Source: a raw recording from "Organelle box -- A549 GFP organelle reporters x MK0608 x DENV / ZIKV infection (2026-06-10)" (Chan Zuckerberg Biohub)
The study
Live A549 human lung adenocarcinoma cells carry one GFP organelle marker and one mCherry virus reporter. They are uninfected or infected with dengue or Zika virus, with MK-0608 (an inhibitor of viral genome replication) or its solvent DMSO.

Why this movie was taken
It is one of 16 fields filmed with this marker in the Zika plus DMSO well; other wells hold Zika plus MK-0608 and uninfected cells with either treatment. Top left: GFP-G3BP1, a stress granule marker (maximum projection, perhaps not the cells' whole depth). Top right: label-free phase, one plane. Bottom left: mCherry pAL17, a Zika translocation sensor; from general knowledge, such sensors are anchored in the endoplasmic reticulum and move to the nucleus once cut by the viral protease. Bottom right: merge, GFP green, mCherry magenta. Four frames, at 0, 6, 12 and 18 h after the first; filming began a few hours after virus was added, dose not given. 0.352 µm per pixel. Fluorescence has fixed contrast and gamma 0.7, and bright parts can saturate; no bleaching, drift or focus correction. Cells may move, divide or detach unseen between frames; fields may overlap.

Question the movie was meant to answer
Do the distributions of G3BP1 and the Zika sensor, or the cells' appearance, change over 18 h, and if so, in which cells and when?

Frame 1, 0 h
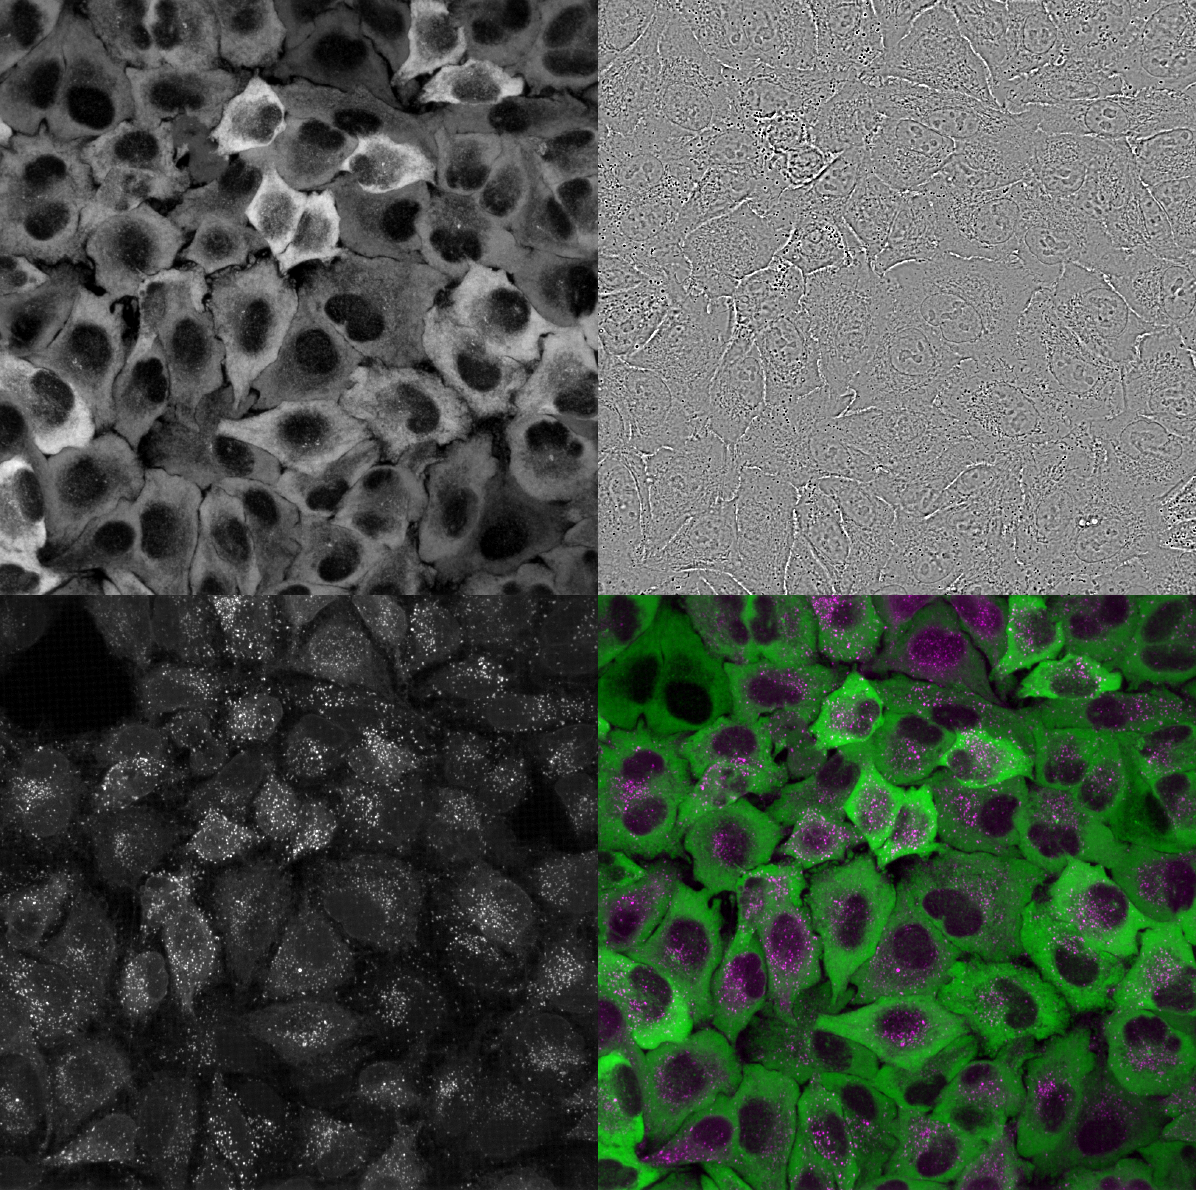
These A549 lung epithelial cells report on two sides of an infection. G3BP1 is an RNA-binding protein that is normally dispersed in the cytoplasm. When translation initiation stalls, it condenses with untranslated mRNA into stress granules. Zika replicates on endoplasmic reticulum membranes, where its NS2B-3 protease should cut the anchored sensor and send mCherry into the nucleus; a published sensor of this design works that way (PMC9640912). With only DMSO present, replication is unblocked, so the movie asks which cells accumulate protease activity and whether they mount a stress granule response; in other work, Zika often suppresses that response (PMC6613768).

At this point the monolayer looks unstressed. G3BP1 fills the cytoplasm evenly and is excluded from nuclei, with only tiny specks near some nuclei, which uninfected cells have too, and no large granules. Its level varies widely between cells, probably reflecting expression differences. Phase shows flat, nearly confluent cells with intact nuclei and nucleoli, and a few more granular ones.

The sensor forms many cytoplasmic puncta over a dim haze, perhaps mCherry held in lysosomes or aggregates. Uninfected cells carry the same puncta, so these do not indicate cleavage. Most nuclei are no brighter than the surrounding cytoplasm; only about 3% clearly exceed it, no more than in uninfected wells, so the somewhat brighter nucleus near the top edge is as likely leakage as early cleavage. A sensor-negative patch at the upper left holds two nuclei, probably in two abutting cells since a faint border runs between them, and cannot report infection this way.

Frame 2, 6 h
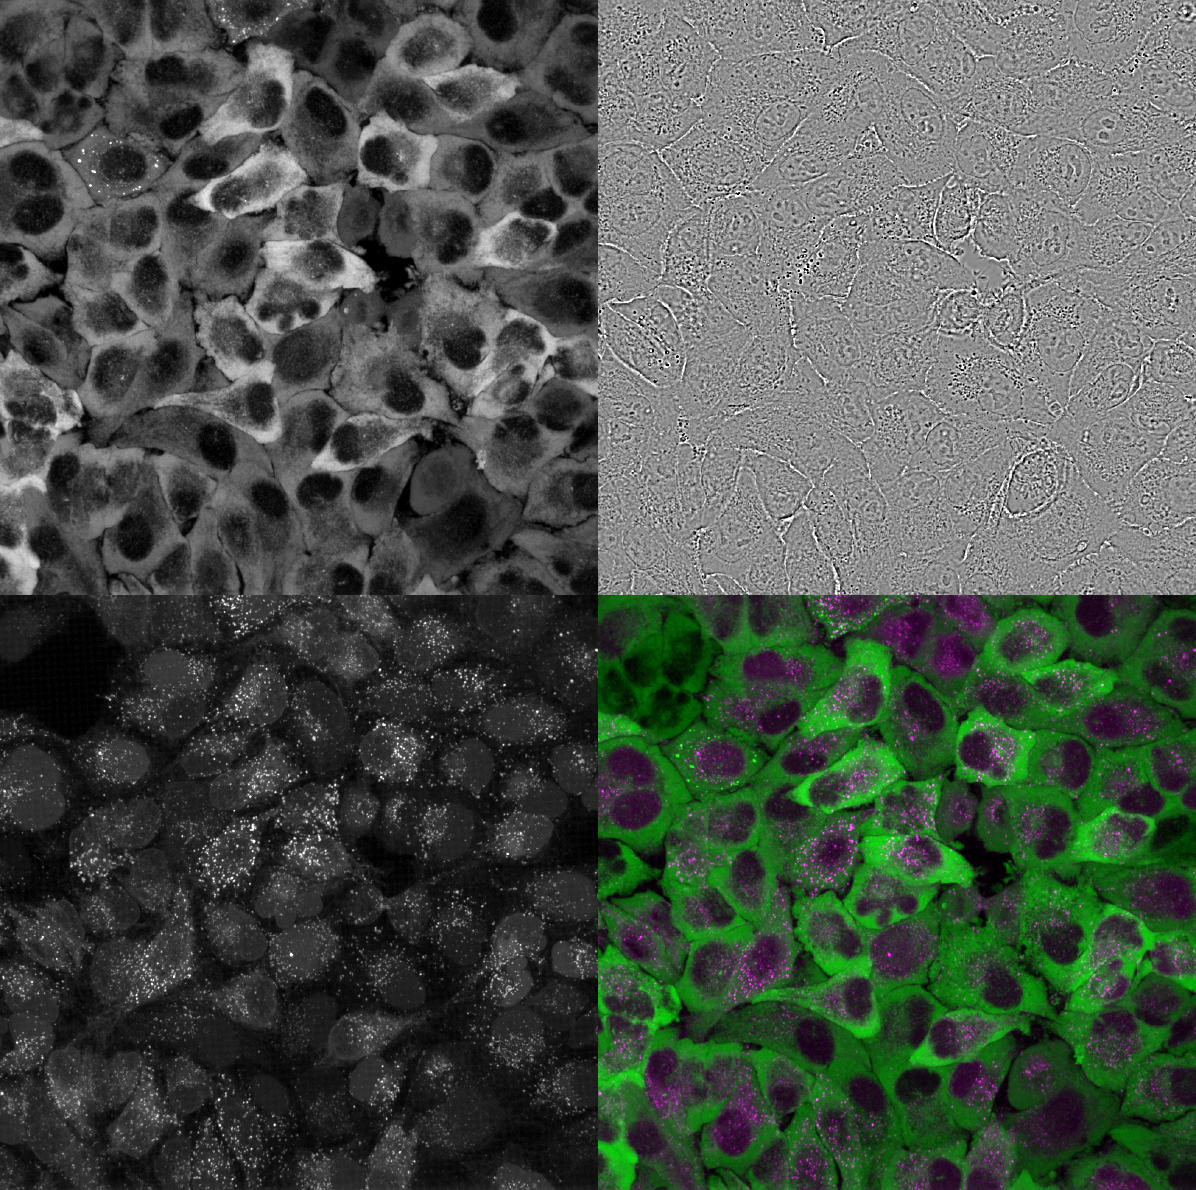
Viral protease activity has probably begun in a minority of cells, and one or two of them have started a stress granule response while most of the monolayer stays calm. In one cell toward the upper left, G3BP1 has condensed into a ring of bright cytoplasmic granules around the nucleus, and a cell at the top edge shows similar, finer ones. The first cell's remaining cytoplasm is fairly dim, as expected if G3BP1 moves from the dispersed pool into granules. Translation initiation has probably stalled there, perhaps because PKR sensed viral double-stranded RNA, though unrelated stress could do the same.

About one nucleus in six now holds smooth sensor signal clearly above its surroundings, against about 3% at the start and about 4% in uninfected wells. The granular cell's nucleus is among the brighter ones, several-fold above its cleared cytoplasm, which links its granules to infection. A binucleate cell at the left edge has both nuclei filled and little cytoplasmic haze but no granules, so granules are not an automatic or immediate partner of cleavage. In most other cells the sensor still sits in puncta and haze.

The sheet is still dividing. A rounded cell at the lower right has G3BP1 throughout, probably mitosis with its nuclear envelope open. Small rounded cells border a new gap, possibly recent daughters or retracting cells. The sensor-negative patch now contains at least three outlined cell bodies, one with a lobed nucleus, so it is probably a group of cells, perhaps including new daughters, rather than one multinucleate cell.

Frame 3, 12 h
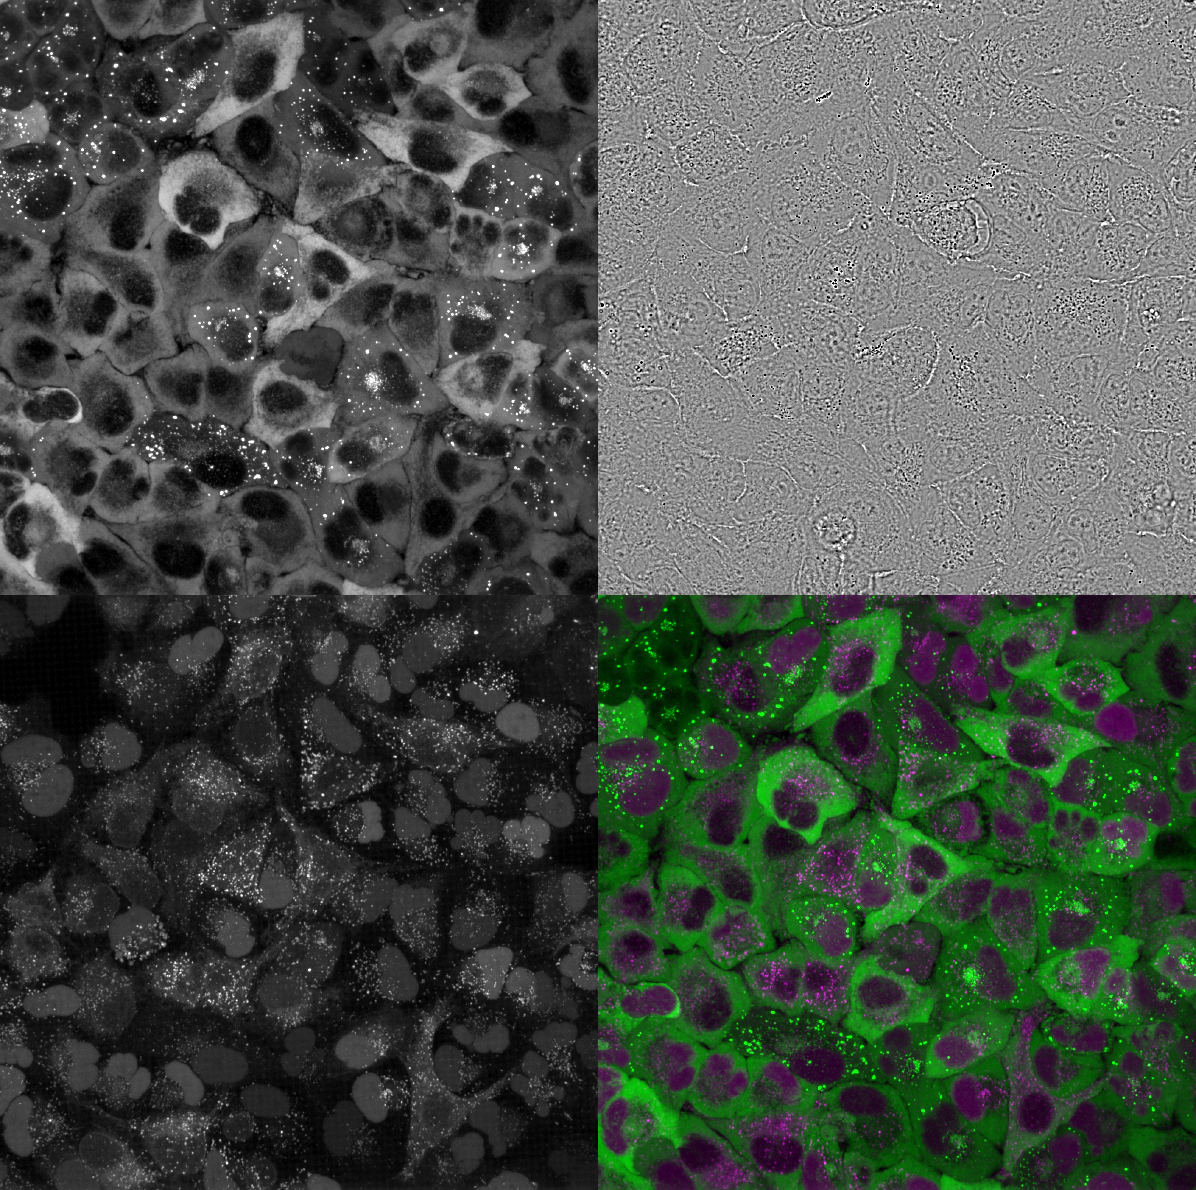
Infection shows itself in both readouts during this interval. The stress granule response has spread from a couple of cells to roughly a third of them, scattered across the monolayer, so translation initiation has probably stalled in many more cells, each on its own schedule. G3BP1 forms bright granules through their cytoplasm, and in several it also forms a dense cluster of smaller ones beside the nucleus, perhaps around the ER where Zika replicates. Many neighbours keep G3BP1 dispersed, which fits uneven infection better than a stress shared by the whole well. The sensor-negative cells have granules too, so the sensor is not needed for them.

Sensor has moved into nuclei on a large scale: about half of the nuclei now stand clearly above their surroundings, up from one in six, and many of these cells have lost their cytoplasmic haze, as expected when protease empties the ER-anchored pool. Uninfected cells keep the haze and dark nuclei. The puncta persist, so they are a poor guide to cleavage.

The two readouts do not match cell for cell. One of the brightest sensor nuclei, at the upper right, more than twice its 6 h level, lies in a cell without obvious granules; Zika may be suppressing granules there, or the readouts may differ in timing. A heavily granular cell at the lower left has only a modest nuclear signal, but it expresses little sensor and its nucleus has brightened since 6 h, so it has probably cleaved what it has.

Cell shape is changing too. A few granule-free cells hold a rounded, smooth G3BP1 area beside a notched nucleus; in one, where small rounded cells bordered the gap at 6 h, the nucleus is a bright crescent and phase shows clear vacuoles. In other work Zika gathers ER into such a compartment and bends the nucleus around it (PMC8699624). A central rounded cell has G3BP1 throughout with a dark bar, probably a metaphase plate, so division continues, and the gap has closed.

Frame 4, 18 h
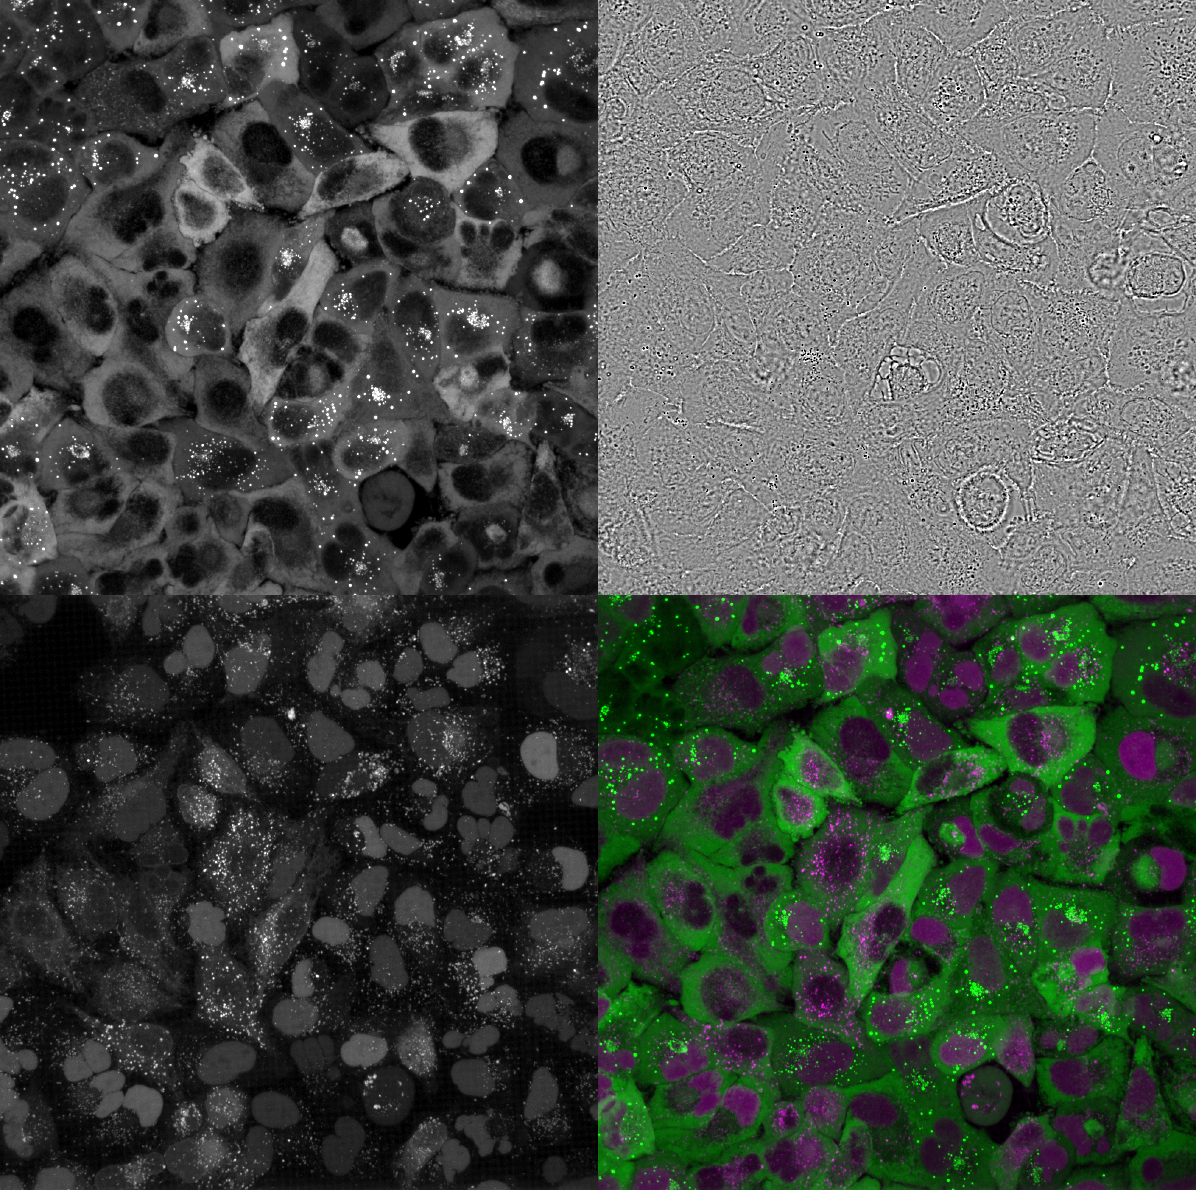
Infected cells are now reorganising the cytoplasm beside the nucleus as well as holding granules. Several granule-bearing cells keep their G3BP1 foci, including compact clusters beside the nucleus, so the stress response is probably sustained, though granules could dissolve and reform between frames. More cells have joined them, bringing the share to somewhat under half, including one with several nuclei near the top. Total G3BP1 signal has fallen by about a quarter since the start, most of it in this interval, whereas uninfected wells lose about a tenth or less; reduced synthesis under translational repression is a possible cause. Granules alone do not measure that arrest: in A549 cells one study found Zika triggers PKR-dependent eIF2α phosphorylation without a detectable block in protein synthesis (PMC10653888).

Smooth G3BP1 masses beside the nucleus are now more distinct and denser in a few cells. In one at the right edge, the mass sits against a crescent-shaped, sensor-bright nucleus, and phase shows a large ring-like enclosure. The bright nucleus at the upper right, probably that seen at 12 h, is brighter still; its cell still lacks granules, but its nucleus is now indented by such a mass. Zika is known to gather ER into a rounded perinuclear compartment that bends the nucleus into a bean shape (PMC8699624), the likeliest cause, but an engulfed cell could look similar in the ringed examples. A vacuolated central body with a crescent nucleus lies where a cell was in mitosis at 12 h, with another sensor-bright nucleus beside it, perhaps its two daughters.

The share of sensor-positive nuclei has levelled at about half, while the brightest have grown brighter, so cleavage is deepening in cells already infected more than spreading. A group left of centre keeps dark nuclei and hazy cytoplasm. Other cells still cycle: a strongly G3BP1-positive cell has apparently become two granule-free cells, and a rounded one looks mitotic.

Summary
G3BP1 stays dispersed while translation runs and condenses with stalled mRNA into stress granules. The sensor should report Zika protease activity by releasing mCherry from the ER to the nucleus. At 0 h, G3BP1 was dispersed, apart from tiny specks, and sensor lay in cytoplasmic haze and puncta, as in uninfected cells. By 6 h, two cells had bright granules and about one nucleus in six held smooth sensor signal, including a pair in a binucleate cell at the left edge. The main change came between 6 and 12 h, when about half of the nuclei became sensor-positive and roughly a third of cells formed granules. By 18 h, granules were in somewhat under half of the cells, the share of sensor-positive nuclei had levelled while the brightest brightened, total G3BP1 signal had fallen by about a quarter, and smooth perinuclear G3BP1 masses beside bent nuclei, first seen at 12 h, were more distinct. Uneven timing suggests infection advancing cell by cell. The sheet stayed nearly confluent and some cells apparently kept dividing.

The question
Yes, all three readouts change, but in only some cells. Granules are rare at 6 h, common at 12 h and a little more so at 18 h. Nuclear sensor rises from 6 h, jumps by 12 h and then plateaus; at 18 h a group left of centre still has dark nuclei, hazy cytoplasmic sensor and no obvious granules. Vacuoles and enclosed masses appear by 12 h and are clearest at 18 h. A second field of this well behaves the same way. One uninfected field with each treatment shows neither granules nor nuclear sensor, so the changes depend on the virus. Of two Zika plus MK-0608 fields, one stays almost unchanged and the other shows a weaker rise, with nuclear sensor growing from 12 h and few granules until 18 h, so genome replication probably drives both, with incomplete block. Six-hour gaps still limit tracking of single cells, and sensor-negative cells cannot report protease activity.

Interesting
1. Protease activity may precede granules. Nuclear sensor reaches one nucleus in six at 6 h, when only two cells have granules, and the left-edge binucleate cell has nuclear sensor without granules at 6 h, then both at 12 and 18 h. Some sensor-bright cells remain granule-free, so the delay may vary or Zika may suppress granules. Moderate confidence for the order; test by imaging every 15–30 minutes and staining for double-stranded RNA and phosphorylated eIF2α.

2. Smooth G3BP1 masses sit beside indented, sensor-bright nuclei, often in cells without granules. Other work describes a compact, ring-shaped or spherical Zika compartment made of ER beside a bean-shaped nucleus (PMC8699624), and G3BP1 copurifying with replication complexes (PMC6613768). The masses could be G3BP1 drawn into such compartments, cytoplasm crowded by remodelled ER, or engulfed cells. The masses are clear, their identity uncertain. Test with NS3 and ER staining, correlative electron microscopy, and cycloheximide, which should dissolve true stress granules but perhaps not these.

3. Two of the clearest vacuolated cells with crescent nuclei lie where rounded or mitotic cells were six hours earlier, beside the gap (6 to 12 h) and at the centre (12 to 18 h). Cells leaving mitosis may be prone to this remodelling, or it may be chance. Lobed nuclei alone are not a sign of Zika, since uninfected and MK-0608 wells have them too. Low confidence; test with a live DNA dye and continuous tracking through division.

